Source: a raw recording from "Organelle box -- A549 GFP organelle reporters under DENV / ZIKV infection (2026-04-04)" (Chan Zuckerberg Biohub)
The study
Live A549 human lung adenocarcinoma cells, each well carrying one GFP-tagged organelle marker, were imaged in 3D on a spinning-disk confocal under three conditions: uninfected, dengue virus or Zika virus. The collection allows organelle markers to be compared across these conditions. With this marker there are nine fields per condition, one well each.

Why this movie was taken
It is one dengue field (well D2) of that collection, not chosen for what it shows. Left panel: GFP-tagged EDC4, a P-body marker, in grey. Right panel: label-free phase of the same field, one plane. Five frames, at 0, 6, 12, 18 and 24 h after the first frame; filming began a few hours after virus was added, dose not given. 0.352 µm per pixel. GFP is a maximum projection that may not span the cells' whole depth, shown at reduced size with gamma 0.7 and fixed contrast; the brightest parts can saturate. No correction for bleaching, drift or focus was added. No channel reports which cells are infected, and cells can move, divide or detach unseen between frames. Fields of one well may overlap and are not independent replicates.

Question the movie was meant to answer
Over 24 h in a dengue-treated well, what happens, if anything, to the EDC4-GFP signal and to the cells' number and shape?

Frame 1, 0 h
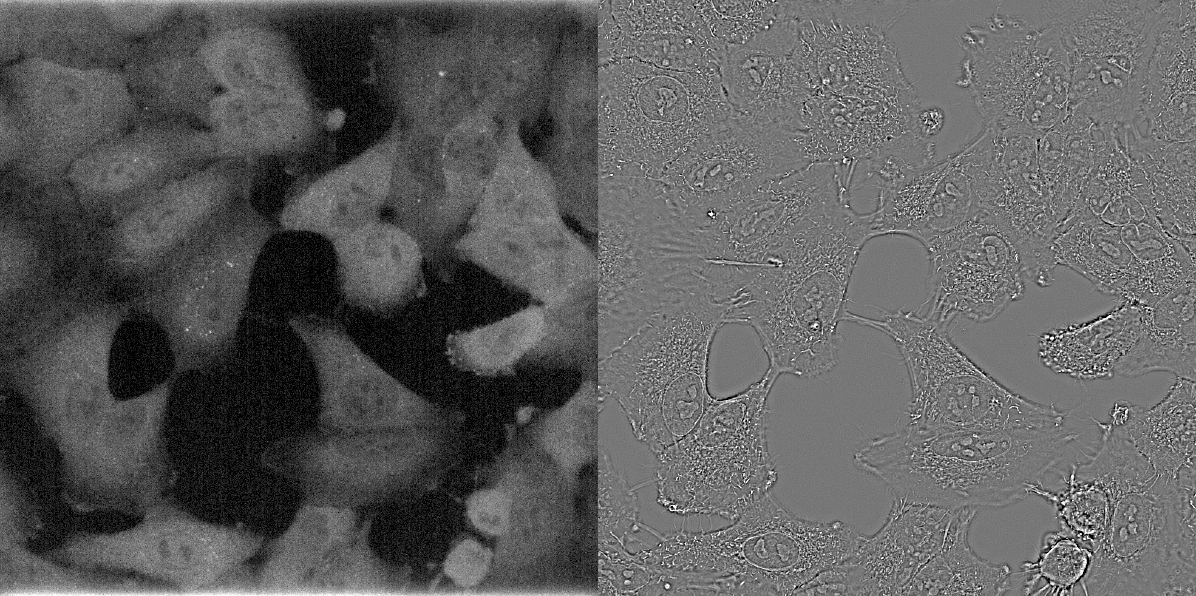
These A549 lung epithelial cells carry GFP on EDC4, a scaffold that brings the decapping enzyme DCP2 together with its activator DCP1a. In other work, EDC4 and its partners exchange between a dissolved cytoplasmic pool and P-bodies, condensates of untranslated mRNA and decay factors, so bright puncta report assembled P-bodies and haze reports mostly dispersed protein. Dengue virus copies its RNA on remodelled ER membranes in the same cytoplasm, and flaviviruses have been reported to reduce P-body number, partly by diverting their components. The movie asks whether EDC4 redistributes and whether the cells survive, divide or change shape.

A few hours after virus addition, most EDC4-GFP is diffuse. It fills the cytoplasm and also appears over many nuclei, where darker spots match the nucleoli seen in phase; cell autofluorescence may add to this weak haze. Puncta are sparse and uneven: one cell beside the central gap holds a scatter of small ones, probably P-bodies, while many neighbours show few or none. Most cells are flat and well attached, forming an incomplete sheet with open gaps. A few are compact and brighter, probably because they are thicker; the two rounded ones could be dividing, loosely attached or dying. Nothing yet identifies infected cells.

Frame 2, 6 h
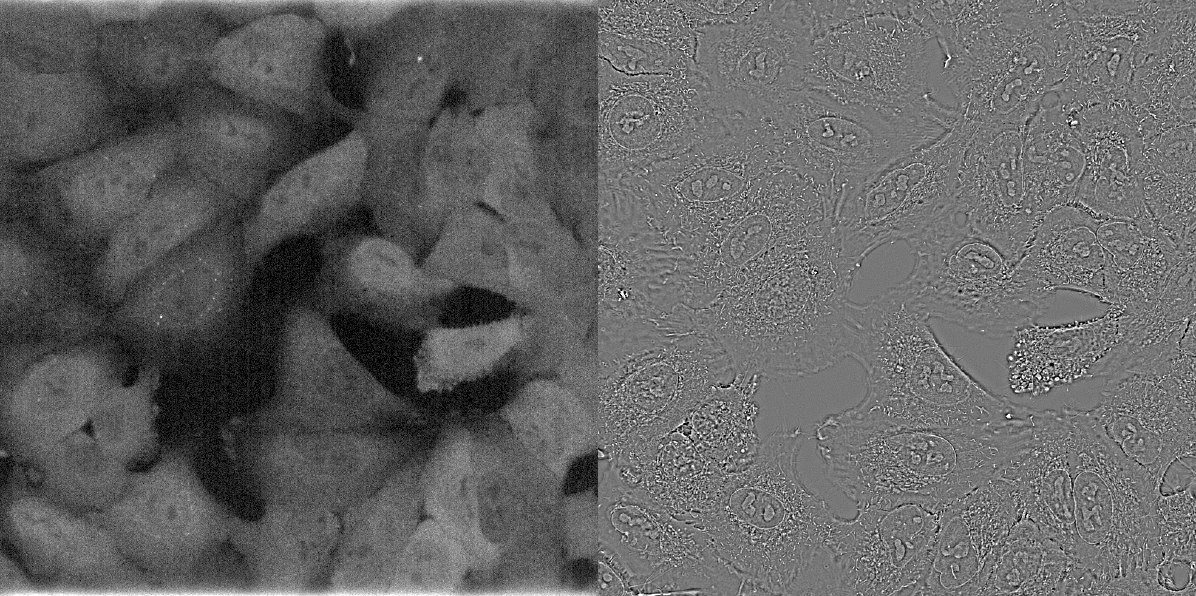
The cells are still growing and moving like a healthy epithelial sheet: they have spread and migrated into much of the open space, closing the small left-hand gap and narrowing the central ones. The lower right is more crowded, and the two rounded cells there are no longer seen as such. They may have flattened or divided, but unseen movement or detachment over 6 h is also possible, so neither their fate nor division can be established.

EDC4-GFP remains mainly diffuse, with no general gain or loss of puncta. The cell beside the central gap probably still holds P-bodies, now seen as an arc of puncta around its apparent nucleus; most neighbours still show few.

The compact cell in the right-hand gap keeps its knobbly edge, and a cell beside the lower-left gap now looks granular and ragged. This could be local retraction, blebbing or stress; it does not identify infection.

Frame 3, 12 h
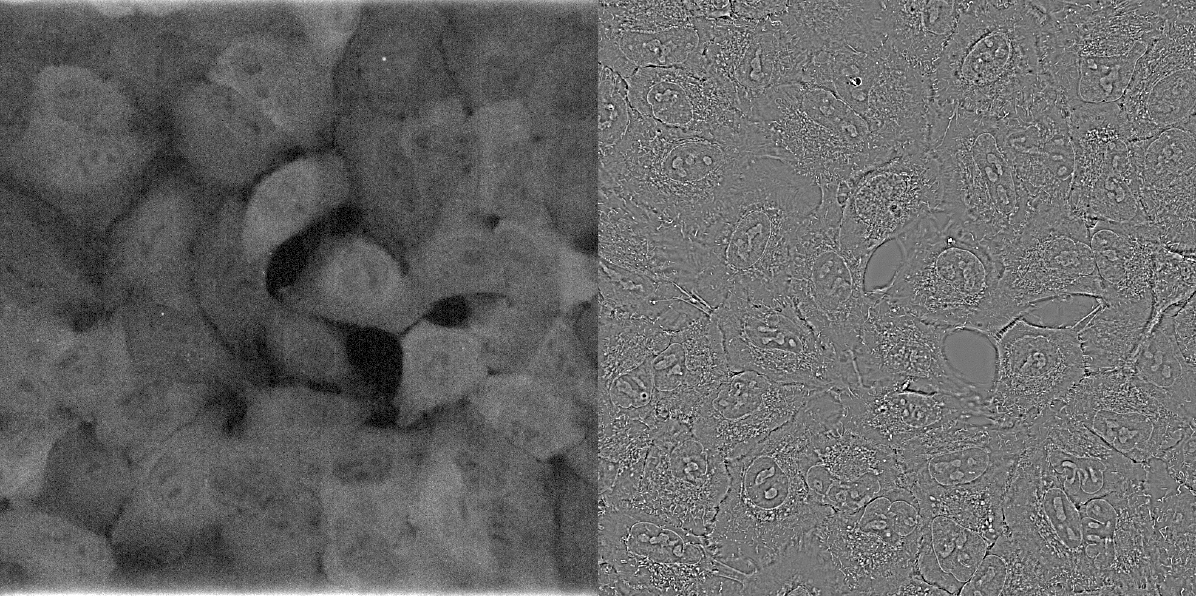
The epithelial sheet has almost closed: cells have spread into the large central and lower-left openings, leaving a few small gaps bordered by smooth cell edges. Nuclei are clearly more numerous and closer together, especially in the lower half, so cell number has probably risen through division, inward migration or both; no division is caught. In that crowded half, a few nuclei are now notched or bent around a dense granular cluster of organelles. Crowding and normal gathering around the centrosome could do this, but in A549 cells West Nile and Zika virus replication sites also gather on one side of the nucleus (PMC13288479), so infection is possible and unproven. There is no widespread rounding or cell loss by 12 h.

EDC4-GFP is still mostly diffuse, but distinct puncta have dropped from about 20 in the field to about six, largely because the arc of probable P-bodies is gone. A cell near its former position, probably the same one, has one bright spot and a few faint ones. Its P-bodies may have dissolved, merged or left the imaged depth; one cell cannot show a viral effect. One bright spot in a cell at the upper right of the centre has stayed since 0 h.

The knobbly cell is no longer seen; a smooth, flatter cell beside the remaining gap may be it, respread. The ragged lower-left cell cannot be traced either, so neither supports progressive death.

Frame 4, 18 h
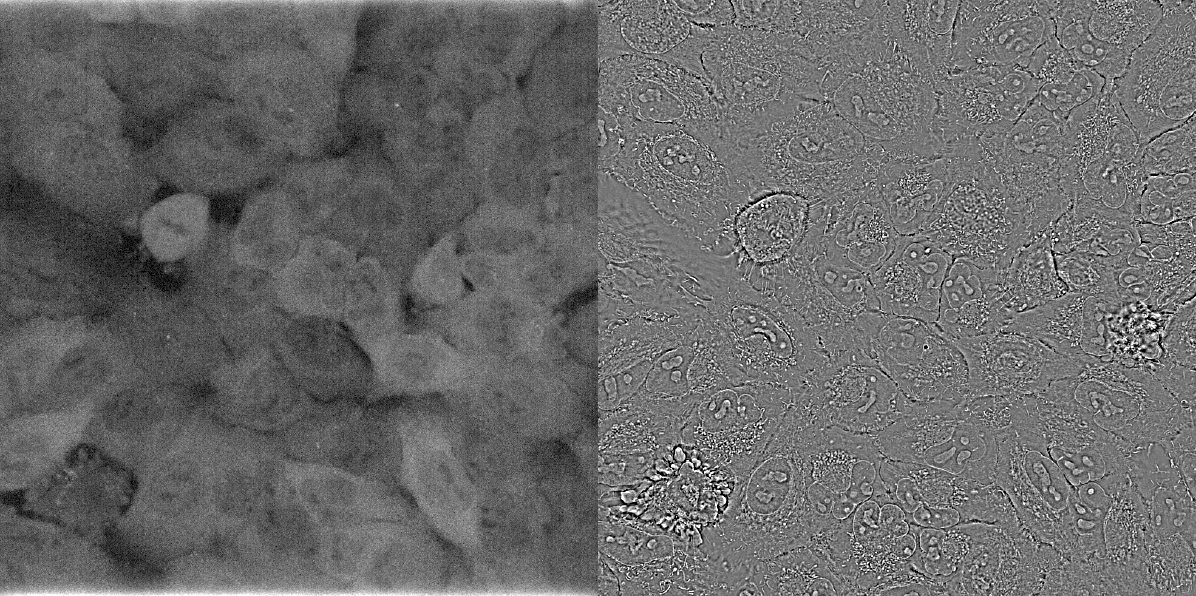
The sheet has now sealed nearly all its central gaps, and both division and probable cell death appear within it. One cell left of centre has rounded up, held by short fibres at its edge, and diffuse EDC4-GFP fills it except for a narrow central bar, roughly 10 µm long. That is probably a metaphase plate, with condensed chromosomes excluding the protein. It shows no clear puncta, fitting reports that P-bodies dissolve in mitosis, but most neighbours lack them too. Proliferation therefore probably contributes to the crowding.

Two other cells, at the lower left and far right, are covered in blebs, suggesting apoptosis or another form of death. The lower-left one is dimmer than its neighbours with bright granules, probably because soluble protein has leaked out or the cell has fragmented; these granules need not be P-bodies. Two cells cannot tie death to dengue.

Many of the flat, living cells have changed inside: their nuclei are now lobed or horseshoe-shaped, each wrapped around a compact granular cluster, where most were oval at 0 h. This extends the change seen in a few cells at 12 h. Flaviviruses, dengue included, concentrate ER into large replication compartments beside the nucleus (PMC10754076), which could press it in; crowding or organelles packed at the centrosome could look the same, and phase does not show what the clusters contain. EDC4-GFP does not gather visibly there: it stays mainly diffuse with few puncta.

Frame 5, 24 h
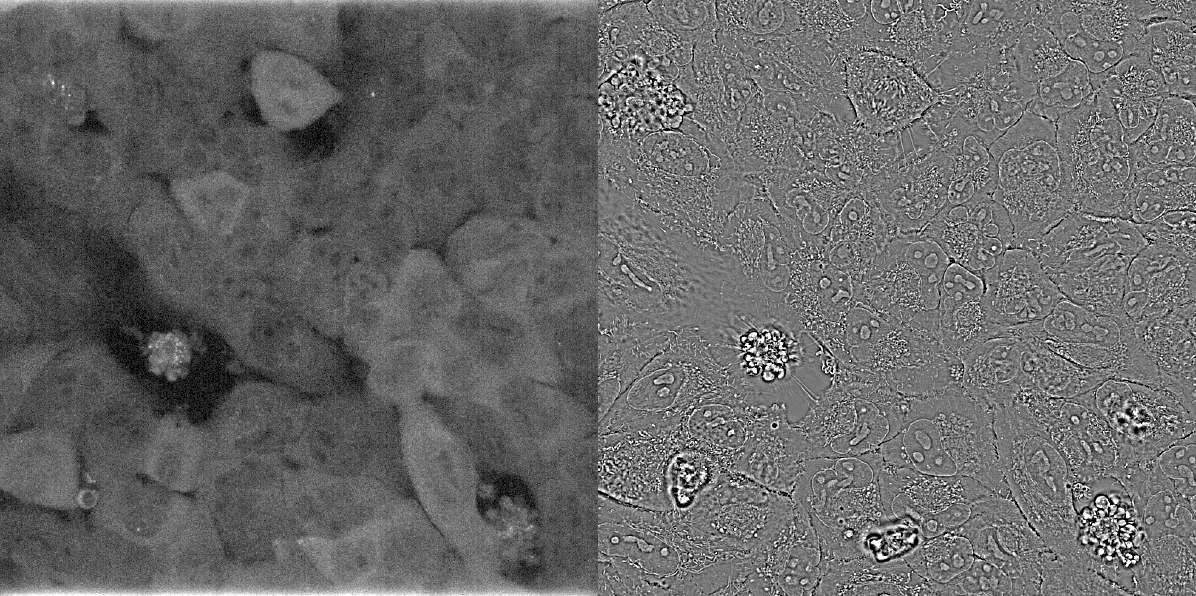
Cell death is now more evident, although most of the sheet survives. Three cells are covered in blebs, at the upper left, left of centre and lower right, suggesting apoptosis or another form of death. The two blebbing cells from 18 h are gone; compact bodies in their neighbourhood may be their remnants, on or inside other cells.

The left-of-centre cell sits in a newly opened gap, so it has probably contracted from the sheet. It lies where a flat cell with a curved nucleus was at 18 h and is probably that cell; the displaced mitotic cell, whose outcome is unseen, is less likely. All three blebbing cells contain bright EDC4-GFP granules, which may be P-bodies, protein concentrated by shrinkage, or autofluorescent debris. Near the top, another cell has drawn in and brightened without blebbing, held by thin fibres; it may be entering division or beginning to contract.

Living cells remain crowded, and many still have lobed nuclei folded around a dense granular cluster, so this internal change has persisted for at least 6 h. EDC4-GFP in them is mainly diffuse, with only about three distinct puncta outside dying cells. Over 24 h the cells filled the openings and probably multiplied, while the few cells with visible P-bodies mostly lost them. Late deaths and altered nuclei could reflect dengue, crowding or imaging stress; this field alone cannot distinguish them.

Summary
EDC4 supports mRNA decapping and, in other work, exchanges between dispersed cytoplasmic protein and P-bodies. At 0 h, most EDC4-GFP signal was diffuse, with sparse puncta; one cell beside the central gap held several probable P-bodies. An arc of puncta around a nucleus there at 6 h was gone by 12 h, through dissolution, merging, movement out of the imaged depth or replacement by another cell.

Meanwhile, the A549 cells spread and migrated into open space, nearly closing the sheet by 12 h and sealing nearly all its central gaps by 18 h. Nuclei became more crowded, and a rounded cell with a probable metaphase plate at 18 h supports proliferation. From 12 h in a few cells, and in many by 18 and 24 h, nuclei became lobed or horseshoe-shaped around a dense granular cluster. Death then became evident: two blebbing cells at 18 h and three others at 24 h, one in a newly opened gap, with compact probable remnants elsewhere. Most cells remained attached. The clusters resemble the juxtanuclear membrane compartments flaviviruses build (PMC10754076), but no viral or ER marker shows what they are.

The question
The movie answers this partly. EDC4-GFP stayed mostly diffuse, and the haze did not weaken: signal in covered areas was slightly higher at 24 h than at 0 h, perhaps because the sheet thickened. Distinct puncta outside dying cells fell from about 20 at 0 and 6 h to six to eight at 12 and 18 h and three at 24 h. Much of that fall came from one cell, and faint or out-of-depth P-bodies may be missed, so it is not a demonstrated sheet-wide loss.

Nuclei in the field roughly doubled by eye, from about 30 to about 60, through division, migration or both. Cells changed from spread shapes beside open gaps to a crowded sheet with lobed nuclei, with a few blebbing at 18 and 24 h. Infected cells are unmarked. In one uninfected field from the same experiment the sheet closed similarly; it had some notched nuclei, apparently fewer, and no blebbing cells at 18 or 24 h. Two other dengue fields from this well had blebbing cells at 24 h. That makes a dengue effect plausible, but one well per condition cannot establish it.

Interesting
1. Bright granules appear in dying cells at 18 and 24 h, including the contracted cell in the gap. EDC4 could be condensing during death, but shrinkage or autofluorescence is equally plausible; confidence is low. Imaging a second P-body protein, a caspase reporter and GFP-negative cells would help.

2. Lobed nuclei cup granular clusters from 12 h onward. Dengue replication compartments could be pressing on the nucleus, as viral replication sites gather on one side of the nucleus in A549 cells infected with West Nile or Zika virus (PMC13288479); crowding could contribute. The shape change is clear, its cause unknown. Double-stranded RNA and ER staining, with uninfected wells matched for density, would test this.

3. Compact bodies at 24 h lie on or within the sheet, two of them in the neighbourhood of the 18 h blebbing cells. Epithelial neighbours may be engulfing corpses, as reported elsewhere; confidence is low to moderate because one phase plane cannot show enclosure. Frequent 3D imaging with membrane and acidification markers could test this.

4. Probable P-bodies differed greatly between neighbours at 0 and 6 h. Cell-cycle stage, stress, reporter level or infection could explain this. The unevenness is fairly clear, its cause unknown. DCP1a staining with cell-cycle markers and viral RNA detection, alongside uninfected wells, could separate these causes.

